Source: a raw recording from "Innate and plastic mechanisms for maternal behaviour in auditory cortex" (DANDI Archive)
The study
Mouse pups away from the nest emit ultrasonic distress calls, and virgin females can learn to retrieve them while co-housed with a mother and litter. The authors imaged calcium in excitatory or inhibitory neurons of the auditory cortex of female mice during tones, recorded pup calls and tempo-morphed calls, at stages before and during co-housing.

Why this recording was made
It is one of many, collected to ask how much of the cortex's sensitivity to pup calls is innate and how experience and oxytocin shape it. This C57BL/6 virgin had not yet met pups. Prototypical calls (those with the most common interval between syllables) were played; sound times are not stored, so no change can be tied to a call. In vivo two-photon imaging of a calcium indicator (type not recorded) in inhibitory neurons; a cell brightens as calcium rises with firing. One grey panel, 3.9 frames per s, 58.62 s, from raw frames 87-320 of 1220; scale not recorded. Running mean of 5 frames (1.3 s) and slight smoothing blur fast events; flickering grain is photon noise. Contrast is fixed; motion and bleaching are uncorrected; the view may be rotated or mirrored. The clip was not chosen for its content and may be uneventful.

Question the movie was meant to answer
Do inhibitory neurons of a pup-naive female change in brightness during a session of prototypical pup calls, and if so which cells, when and for how long?

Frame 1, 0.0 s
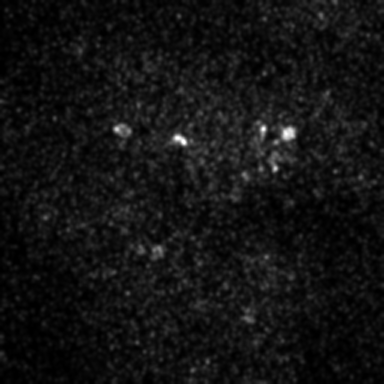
Inhibitory neurons of the auditory cortex, which make up roughly a tenth to a fifth of cortical neurons in mice, release GABA onto nearby excitatory cells and onto each other, and so set how strongly and how precisely in time the local circuit answers sound. Spikes open voltage-gated calcium channels, and the indicator brightens as calcium enters, then fades over a second or so as pumps and buffers clear it. This female has never met pups, so the recording asks whether her inhibitory cells already change their firing during calls with typical syllable timing, before experience and oxytocin could have reshaped them.

At the start, only a handful of labelled cells stand above a dim background, as expected for a sparse class. One soma is a ring around a darker centre, probably because the indicator is kept out of the nucleus. Well along from it lies a compact, evenly bright soma, with a small tapered body and fainter patches beside it, perhaps processes or cells only grazed by the focal plane. Between them, a bright crescent may be the edge of another soma. A faint pair sits apart. One frame cannot separate high calcium from high indicator expression, so this is only the baseline.

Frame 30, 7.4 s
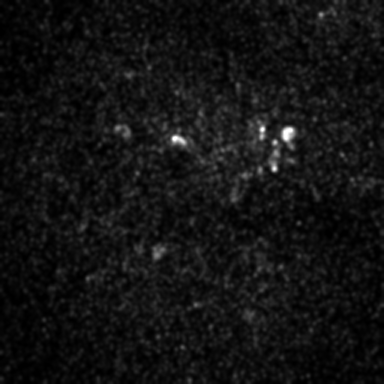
The inhibitory cells are not changing together. The compact soma dims over the first few seconds, then recovers to its brightest by 7.4 s, while the ring-shaped soma fades early and stays faint. The first cell probably fired less and then more, with calcium being cleared and then re-entering, while the second probably settled to a lower rate. Opposite directions argue against bleaching or a laser change, but a slight shift in focal depth could also alter each cell differently, and the ring's change from closed to open fits that. No call time is known, so neither change can be called a sound response.

The compact soma shows a darker centre when dim, at about 3.6 s, so it is not evenly filled as first noted. The crescent stays bright, and a thin process intermittently shows leading from it, supporting a neuron's edge or proximal dendrite. The tapered body now resolves into two beads, perhaps swellings along a neurite. The faint pair shows no clear event.

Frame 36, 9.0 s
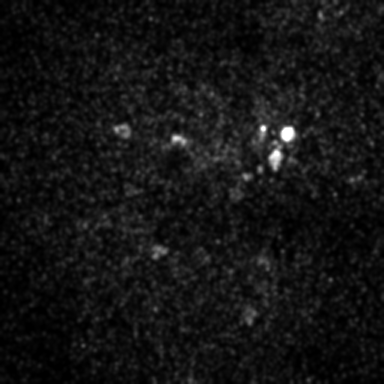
A small spindle-shaped body beside the compact soma is now the most changed structure. At 7.4 s it was a faint string of patches with one bright tip, and from about 8.2 s it fills in and brightens about two-and-a-half-fold by 9.0 s, so those patches probably belong to one cell or thick dendrite. Calcium entry during a burst of spikes could do this, and the averaging would stretke even an abrupt onset into such a ramp. The compact soma beside it fills its notch, becomes a bright disc and gains nearly a third, so the two may share an excitatory input.

However, the ring-shaped soma closes again and brightens by almost half while the crescent dims by about a sixth. Opposite changes like these could mean that the tissue moved slightly in depth, bringing some cells into the plane and others out, although the field does not shift sideways. This weakens the earlier reading that the ring-shaped cell had settled to a lower firing rate. Movement of this size would not easily account for the spindle-shaped cell, whose gain is far larger than that of any other structure, so its firing is the better explanation there.

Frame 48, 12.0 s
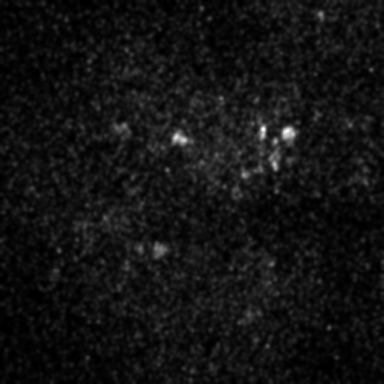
The spindle-shaped cell is probably clearing calcium after a brief bout of firing. It peaks near 9.5 s, then fades steadily to a faint outline by 12.0 s, so its rise and fall together last roughly three to four seconds. Pumps and buffers lowering calcium as spiking slows could produce this gradual decline. The compact soma begins to fall almost as early, from just after 10 s, but loses its brightness more slowly at first: it reaches half of its decline a little under a second after the spindle-shaped cell. Part of it clips on the display, so its true peak is hidden, but its fall is not.

The ring-shaped soma keeps brightening to about 10.2 s, then fades and opens, while the crescent thickens and brightens slightly. A faint body on the far side of the field also roughly doubles near 10 s and then fades. These opposite changes fit a small movement in depth that then reversed. But the spindle-shaped cell fades before the ring-shaped one changes, and its swing is several times larger than theirs, which favours real calcium decay in it. The faint pair shows no clear event.

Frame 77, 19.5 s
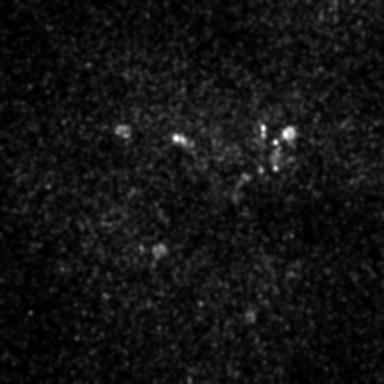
The compact soma is still fluctuating without settling: it dims by 13.3 s, brightens at 14.6 s, dims with a notch at 15.9 s, then peaks near 16.9 s and keeps a bright rim at 19.5 s. Intermittent firing, with calcium partly cleared between bouts, could do this. However, the larger cell of the faint pair also changes outline, tighter at 13.3 and 15.9 s and broader at 14.6 s, so small depth shifts probably contribute.

Movement best explains the change after 16.9 s. The ring-shaped soma closes again by 18.2 s, the smaller partner of the faint pair reappears, and the crescent narrows, later extending into a process. The ring-shaped cell's return repeats its behaviour at 9.0 s, but this time the spindle-shaped body stays dim between two sharp points. That body therefore does not simply follow the ring into focus, which modestly supports real calcium entry in the earlier bout. The points may be neurite swellings rather than parts of the cell. No population-wide response is visible.

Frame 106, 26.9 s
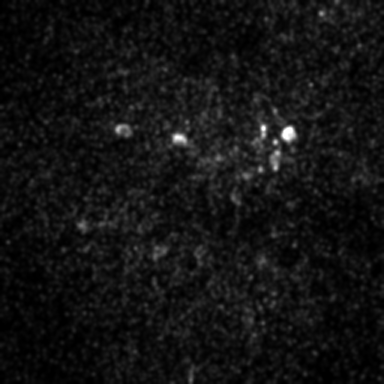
The compact soma goes through two more rises, but much of this is probably the tissue moving in depth. It brightens to a full disc at 22.0 s, dims to a notched rim by 24.3 s, then refills by 26.9 s. Intermittent firing with partial calcium clearance could do this on its own. However, the spindle-shaped body fills and fades in step with it, and the ring-shaped soma is also clearest at 22.0 and 26.9 s. At 26.9 s a thin beaded process, probably a neurite, shows beside the compact soma, while the larger cell of the faint pair fades. A small body on the far side of the field, faintly visible from about 22 s, also persists, so the plane is probably sampling slightly different tissue.

The spindle-shaped body's link to the ring is loose: it is already filled at 25.6 s, when the ring is faint. Shared input to it and the compact soma therefore remains possible, but unproven. The crescent stays bright throughout, with no clear firing event.

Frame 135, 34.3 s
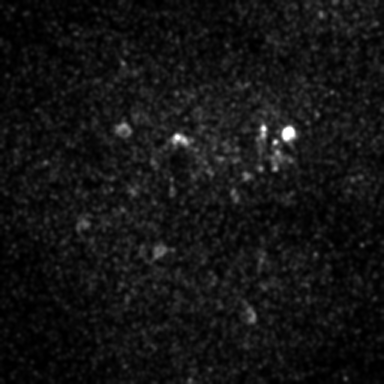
The compact soma holds its longest bright phase so far, probably because it fires in at least two overlapping episodes and calcium is only partly cleared between them. It dims to a notched disc at 28.2 s, refills by 29.4 s, peaks from about 31.2 to 32.0 s, loses about a third of that brightness by 33.5 s, and is rising again at 34.3 s. Part of the soma clips on the display at its brightest, so smaller bouts near the peak could be hidden.

The spindle-shaped body changes far less than it did around 9 s. It fills partly near 31.2 s, as the compact soma peaks, is down to faint patches by 32.5 to 33.5 s, and has begun to brighten again by 34.3 s, when the compact soma is rising too. The two therefore rise at similar times here, with the spindle-shaped body falling away sooner. A weak shared input could do this, but so could a small depth change.

Some depth drift is likely: the larger cell of the faint pair regains its outline from 28.2 s, and another faint cell edge emerges well away from the main group from about 30.7 s, strongest near 32 and 34.3 s. The crescent stays bright, and no population-wide response appears.

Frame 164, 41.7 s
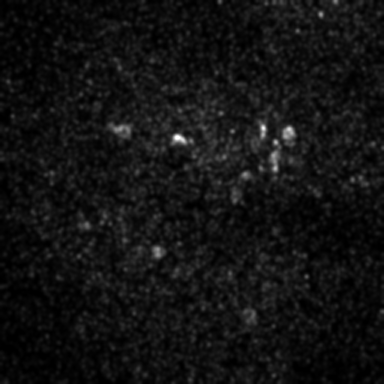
The spindle-shaped cell probably fires a short bout around 40.2 s, with the compact soma brightening beside it. The compact soma ends its long bright phase between 35.6 and 36.9 s and sinks to a dim, incomplete ring by 37.9 s, as expected if spiking slowed and calcium was cleared. From about 39 s both rise within a quarter of a second of each other; by 40.2 s the spindle-shaped cell is more than three times and the compact soma nearly three times its dim level. They then fall together and are half-way down by 41.2 s. Shared excitatory input is plausible.

They do not change alone. The upper bead and the ring-shaped soma each gain about half, the ring staying fainter than the bead, and the far-side body roughly doubles, with a thin process, probably a neurite, showing beside it. The crescent does not change, and the larger cell of the faint pair dims by about a fifth. Such mixed gains and losses fit a small return of the plane in depth, which may account for much of the ring's and some of the compact soma's gain. The spindle-shaped cell's rise is much larger than theirs and remains the better evidence of calcium entry. A wider, weaker activation of several inhibitory cells cannot be excluded.

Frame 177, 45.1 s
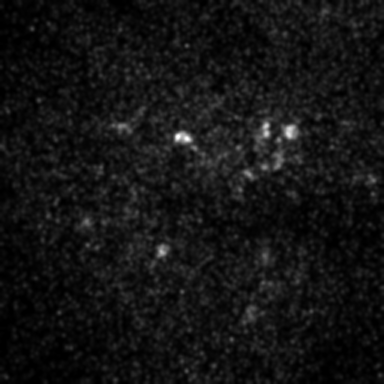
The whole patch of cortex probably moved by the end of this interval, so its last changes say little about firing. By 45.1 s the crescent, compact soma, upper bead and larger cell of the faint pair have all shifted slightly in the same direction, which calcium cannot cause. The ring-shaped soma flattens to a streak, the lower bead returns, the crescent broadens with a process leading from it, and a faint new patch emerges from about 44.5 s, as expected if depth changed too.

The compact soma's recovery is better evidence of activity. It remains an incomplete ring until about 42.7 s, then brightens by 43.5 s, before the sideways shift and while the crescent and upper bead change little. Renewed spiking could do this.

The spindle-shaped body meanwhile opens into a small ring by 44.0 s, probably cytoplasm around a nucleus, favouring a cell over a dendrite. It fades by 45.1 s while the compact soma stays bright, so any shared drive remains inconsistent.

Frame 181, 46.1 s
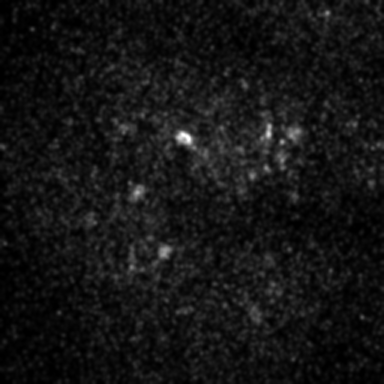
The cortex is still moving, and the imaging plane now cuts through partly different tissue. A soma absent at 45.1 s appears between the crescent and the larger cell of the faint pair, faint at 45.6 s and clear by 46.1 s. A thin upright process, probably a neurite, emerges beside that larger cell. Meanwhile the compact soma dims to a diffuse patch, the two beads narrow into a streak, the spindle-shaped body and ring-shaped soma weaken, and the crescent curls into a hook, perhaps exposing more of one soma's rim. Most structures also continue the same slight sideways shift.

The new soma could have begun firing, since calcium entry would brighten it this quickly. But these simultaneous gains and losses favour movement in depth, and averaging would turn even a sudden displacement into this gradual ramp. The compact soma's fall is therefore weak evidence of reduced firing. In other head-fixed mice, such brain motion often accompanies body movement, but the animal's behaviour is unknown here.

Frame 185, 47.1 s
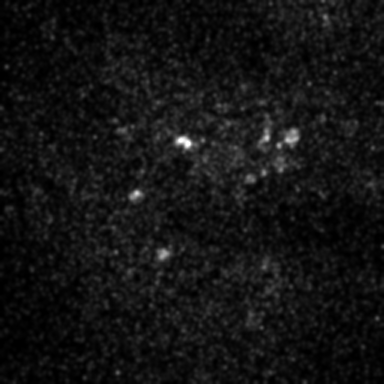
The imaging plane is still shifting through the tissue, so the compact soma's recovery only weakly suggests renewed firing. It goes from a diffuse patch at 46.1 s to a rounder, brighter cell with a darker middle at 47.1 s, as expected when cytoplasm around a nucleus comes back into the plane. Calcium entry could add to this, but the spindle-shaped body beside it stays a faint patch, so the two show no joint bout.

The newly revealed soma brightens at its centre from 46.3 to 46.8 s, then becomes smaller and slightly dimmer by 47.1 s, while the upright process near the larger cell of the faint pair has faded. Brief firing in that soma is possible. However, the crescent is reshaped from a hook into a two-lobed arch, probably a different cut through the same rim, and the main cells shift slightly together, which favours motion. The ring-shaped soma stays faint, and no population-wide response appears.

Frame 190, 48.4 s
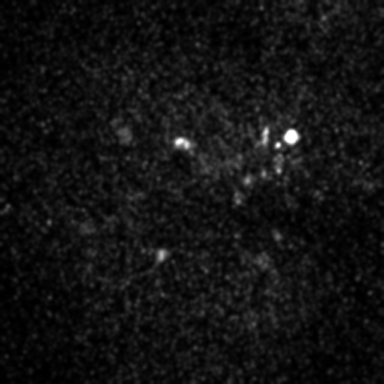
The compact soma and the small structures beside it come back into the focal plane as the tissue movement eases, so its strong recovery is only weak evidence of firing. It goes from a dim, dark-centred cell at 47.1 s to a brighter ring by 47.6 s, then to a filled, clipped disc from 47.9 s, nearly doubling. But the upper bead gains by a similar factor over the same second, and a small round spot beside the compact soma gains even more, as expected for thin structures re-entering a shallow plane. The compact soma does end brighter than it was just before the movement, so calcium entry may add to the return. The spot could be one of its neurites. The spindle-shaped body only sharpens into a thin outline and does not fill, so the two show no joint bout.

The recently revealed soma fades from 47.4 s and is gone by 47.9 s. That fits tissue moving back in depth better than firing, since several other outlines change too: the larger cell of the faint pair tapers, with a thin process, probably a neurite, leading from it by 48.4 s, and faint new patches appear. The crescent dims slightly. No population-wide response appears.

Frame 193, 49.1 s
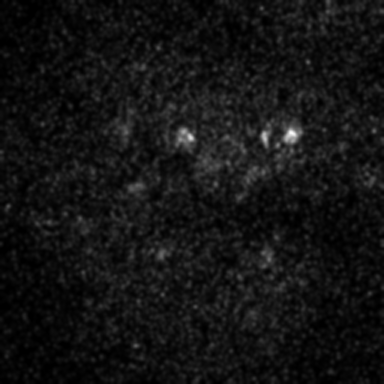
The cortex is moving in depth again, so the compact soma's fall cannot be read as the end of a firing bout. That soma goes from a clipped disc at 48.4 s to a smaller bright core by 48.9 s, and then to a dimmer, notched patch with a faint surround at 49.1 s. Calcium clearance might contribute, but the small spot beside it, the upper bead, the spindle-shaped outline and the larger cell of the faint pair all fade over the same fraction of a second, and the ring-shaped soma blurs to a streak.

The crescent meanwhile spreads into a rounded, patchy cell body from 48.6 s, the best support yet that it was one edge of a soma. A faint patch also emerges between it and the faint pair from 48.9 s, possibly the soma revealed around 46 s. The easing of movement noted at 48.4 s was therefore only a pause.

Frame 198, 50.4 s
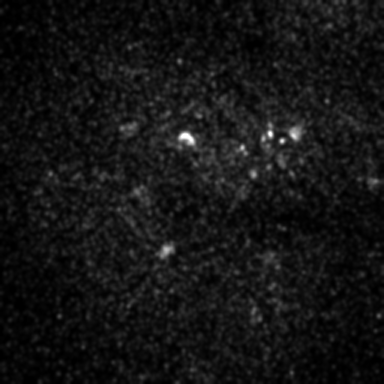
The cortex is still displaced, and the imaging plane cuts a different depth from the earlier one although several outlines sharpen. The main cells have slid together to their furthest point so far, by about two-fifths of the compact soma's width, and the spindle-shaped body and the filled compact soma have not come back. The crescent's neuron goes from a rounded, patchy body to a two-part wedge by 49.7 s, then to a crisp, bright arch by 50.2 s, probably cytoplasm curving over its nucleus. The streak beside the compact soma splits into separate beads, and small bright spots, probably cut neurites or swellings, appear nearby. The crescent's brightening is therefore weak evidence of firing.

The compact soma dims to a fan-shaped patch while its neighbours sharpen, so general defocus does not explain it. Calcium clearance after a bout could, but so could a grazing cut. Well apart from this group, another soma, probably the larger of the faint pair, brightens from 49.4 s, and a thin process becomes faintly visible beside it. Calcium entry may contribute, but its timing matches the movement. The cells show no clear common response.

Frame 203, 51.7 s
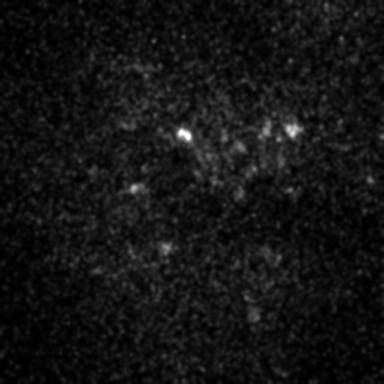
The imaging plane keeps shifting through the tissue, so most changes here still say little about firing. The crescent's neuron, the compact soma and the larger cell of the faint pair all shift slightly in the same direction. The crescent's arch closes into a short, two-lobed wedge by 51.2 s, probably a different cut through the same cytoplasm. The beads and small spots near the compact soma fade steadily from about 50.7 s, as expected for thin neurites leaving a shallow focal plane.

Between the crescent and the larger cell, a diffuse patch becomes compact by 51.2 s and brightens through 51.7 s. It may be the soma revealed around 46 s, and its return during continued movement again favours depth change over firing. The larger cell dims as this happens. The compact soma partly recovers while its neighbours fade, so modest calcium entry is possible, but its outline changes too. No common response is visible.

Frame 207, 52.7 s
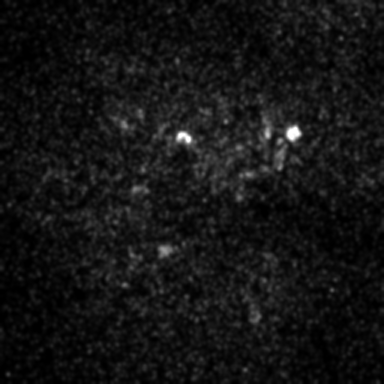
The cortex is probably moving back toward its earlier depth, and this brings the compact soma and its neighbours into the plane together. The compact soma goes from a notched patch to a filled, partly clipped disc between 52.0 and 52.7 s. The spindle-shaped body re-emerges as an elongated outline from 52.5 s, the nearby beads lengthen into a sharper upright streak, and a short process, probably a neurite, shows below them. Over the same second the crescent's wedge reopens into an arch, while the soma between it and the faint pair brightens until about 52.2 s and then fades to a flat streak.

The main cells also shift slightly in a common direction. Renewed spiking could add to the compact soma's gain, but the spindle-shaped body has so far gained an outline rather than filling, so a joint bout cannot yet be claimed. The recently revealed soma's second decline, as familiar outlines return, strengthens the view that depth, not firing, governs it.

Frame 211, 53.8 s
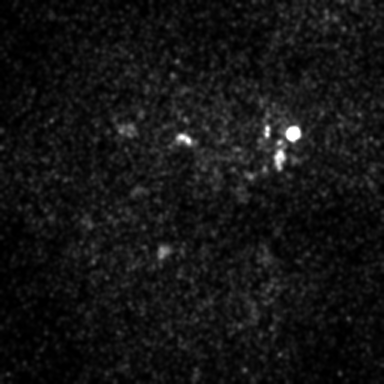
The spindle-shaped cell probably fires again, with the compact soma brightening beside it, the best candidate for a joint bout since 40.2 s. The spindle-shaped cell has only a dim outline at 52.7 s, but its interior fills and brightens steadily from 53.0 to 53.8 s, to more than twice its level before the tissue moved, as calcium entry during repeated spiking would do. The compact soma rounds into a full disc by 53.0 s and is still growing brighter at 53.8 s, although much of it now clips on the display, so the size of its rise is hidden.

Return of the plane contributes early on. The nearby streak sharpens into two beads, the crescent flattens and dims, and the ring-shaped soma returns as a diffuse patch. This partly repeats the arrangement at 9.0 s, when the spindle-shaped cell also filled. However, by 53.8 s the main cells barely shift and the other outlines again match the earlier view, so the movement has largely ended while the spindle-shaped cell is still bright. No population-wide response appears.

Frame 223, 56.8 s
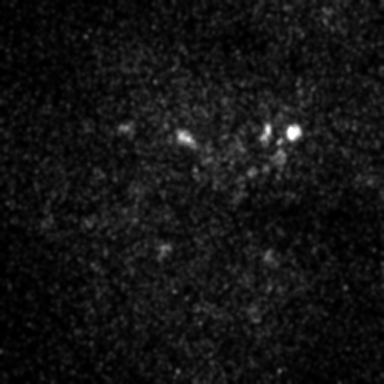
The spindle-shaped cell is probably clearing calcium after its bout. It stays filled to 54.3 s, loses nearly half its brightness by 54.8 s, then fades more slowly to a faint outline by 56.8 s. When the drop begins, the crescent, the beads and the compact soma barely change and the field is steady, so a general loss of focus explains it poorly. At half height this bout lasts a little under two seconds, somewhat shorter than the one around 9 to 11 s.

The compact soma peaks near 54.5 s and declines slowly through 56.8 s, so it again outlasts the spindle-shaped cell, as it did in that first episode but not near 41 s, when the two fell together. The two may share a trigger, with the compact soma firing for longer. Clipping flattens its peak and makes the comparison rough.

Depth drift contributes from about 55.5 s: the crescent extends a faint process and then broadens and dims, the beads widen as the lower one returns, and the ring-shaped soma, half filled until 55.8 s, fades. The last part of the compact soma's dimming is therefore ambiguous. No population-wide response appears.

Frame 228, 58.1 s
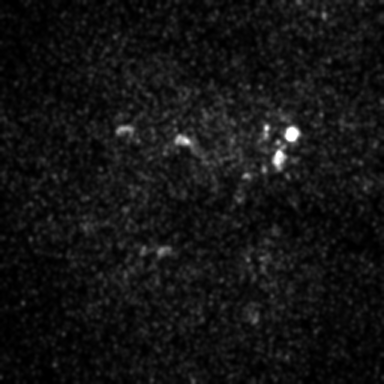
The spindle-shaped cell probably fires again, about four seconds after its last bout began. From a dim outline at 57.1 s, it brightens from 57.3 s and fills to near-clipping by 57.9 to 58.1 s, more than doubling, as expected if calcium enters faster than it is cleared. The compact soma rounds into a full disc by 57.6 s but gains only slightly where it is not clipped, so a joint bout is possible, consistent with a shared but inconsistent drive.

The tissue also moves back toward its earlier position over the same second. The main cells shift slightly together, the ring-shaped soma regains a partial rim by 57.9 s, the smaller partner of the faint pair sharpens, and the crescent narrows with a process trailing from it. However, the spindle-shaped cell starts brightening before the ring returns, and it gains far more than the upper bead, which brightens by only about a quarter. That favours real calcium entry, although a cell passing through focus could still contribute. No population-wide response appears, and without sound times the bout cannot be tied to a call.

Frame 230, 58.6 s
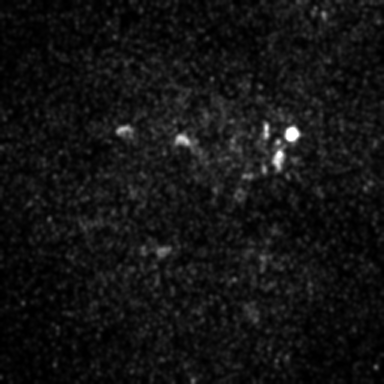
The spindle-shaped cell is probably just past the peak of its latest bout. Its body narrows and dims slightly by 58.6 s but stays bright, so calcium clearance may be starting to outpace entry. The compact soma remains a full, clipped disc, hiding any change in its firing. Depth drift continues: the upper bead lengthens into a two-part streak, the crescent tightens into an arch as its trailing process fades, and a faint small ring, perhaps another soma's rim, sharpens below this group. The spindle-shaped cell's small loss could therefore be partly optical.

Over the clip, two neighbouring structures give the best evidence of changing activity: the spindle-shaped cell in bouts of roughly two to four seconds, and the compact soma in phases of up to about five seconds or more, sometimes together. Most other changes follow movement. Some inhibitory cells probably fire intermittently in this pup-naive female, but no population-wide response appears, and nothing here shows that pup calls drive them.

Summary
Inhibitory neurons release GABA to restrain and time their neighbours' responses. Spiking admits calcium, which brightens the indicator until pumps and buffers clear it. Here only a few labelled cells stand out, and they do not change as one population. The compact soma fluctuates throughout, with long bright phases at about 29-36 s (with a dip near 33.5 s) and from about 53 s to the end, and a dim one at about 37-39 s. The neighbouring spindle-shaped cell probably fires in bouts at about 8.4-12, 39-41.5, 53-55 and from 57.3 s, each reaching two to three times its usual level, while the compact soma is also bright. The last bout is still under way when the clip ends.

The crescent, probably one edge of a soma, stays bright but changes shape. The ring-shaped soma tends to brighten with the compact and spindle-shaped cells, but also as the crescent dims, so its changes probably owe much to depth. Between about 45 and 52 s the tissue shifts sideways, by up to about two-fifths of a soma's width, and in depth: a soma absent earlier appears (brightest near 46.7 and 52.2 s), while the ring and spindle-shaped cells nearly vanish. By 58.6 s the earlier arrangement has largely returned, so those changes were mostly reversible movement rather than altered firing.

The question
The movie answers this partly. Some inhibitory cells do change in brightness, most credibly the spindle-shaped cell, for about two to four seconds at a time, and less certainly the compact soma, for up to about five seconds or more. The best evidence is that the spindle-shaped cell's bouts near 9, 40 and 54 s are far larger than the changes in the crescent and beads can account for, and that the cell drops by nearly half at 54.3-54.8 s while its neighbours and the field stay steady. Near 40 s the ring, the upper bead and a far-side body brighten too, so that event is not confined to two cells, and a small depth change or a weak wider activation may be part of it. Movement makes changes at 45-52 s unreliable, and clipping hides the compact soma's peaks. In two other recordings from pup-naive females, one from this mouse, the field hardly moves and single cells still brighten two-fold or more, so isolated bouts do not require such movement. Without sound times or a silent control, the movie cannot show that calls drive these changes or that any sensitivity is innate.

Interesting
1. Every clear bout of the spindle-shaped cell comes with a bright compact soma (9.5, 40.2, 54, 58 s), but the compact soma also brightens without it (16.9, 21.5 s). They may share excitatory input that the spindle-shaped cell follows only when strong, or be electrically coupled, as a fifth of neighbouring inhibitory cells tested in slices of young mouse somatosensory cortex are (PMC5511827). Confidence is low to moderate, because shared depth shifts could mimic part of this. Motion-corrected imaging with a second, calcium-insensitive marker, then paired recordings, would test it.

2. The compact soma outlasts the spindle-shaped cell by about a second near 11-12 and 55-56 s, but the two fall together near 41 s. They could be different interneuron types with different firing or calcium clearance, or the compact soma may simply fire longer in some bouts. Confidence is low, since the order is not constant and clipping blunts the compact soma's peak. Unclipped, faster imaging followed by staining for parvalbumin, somatostatin or VIP would help.

3. The tissue moves most at 45-52 s. In other awake mice, depth shifts of several micrometres can accompany locomotion and imitate activity (PMC7318612), and arousal changes auditory-cortex activity in ways that differ between cells (PMC10216262), so either could be mistaken for a call response. The displacement here is clear, but its cause is a guess. Filming the face, pupil and running, with volumetric imaging, would separate arousal, sound and depth.

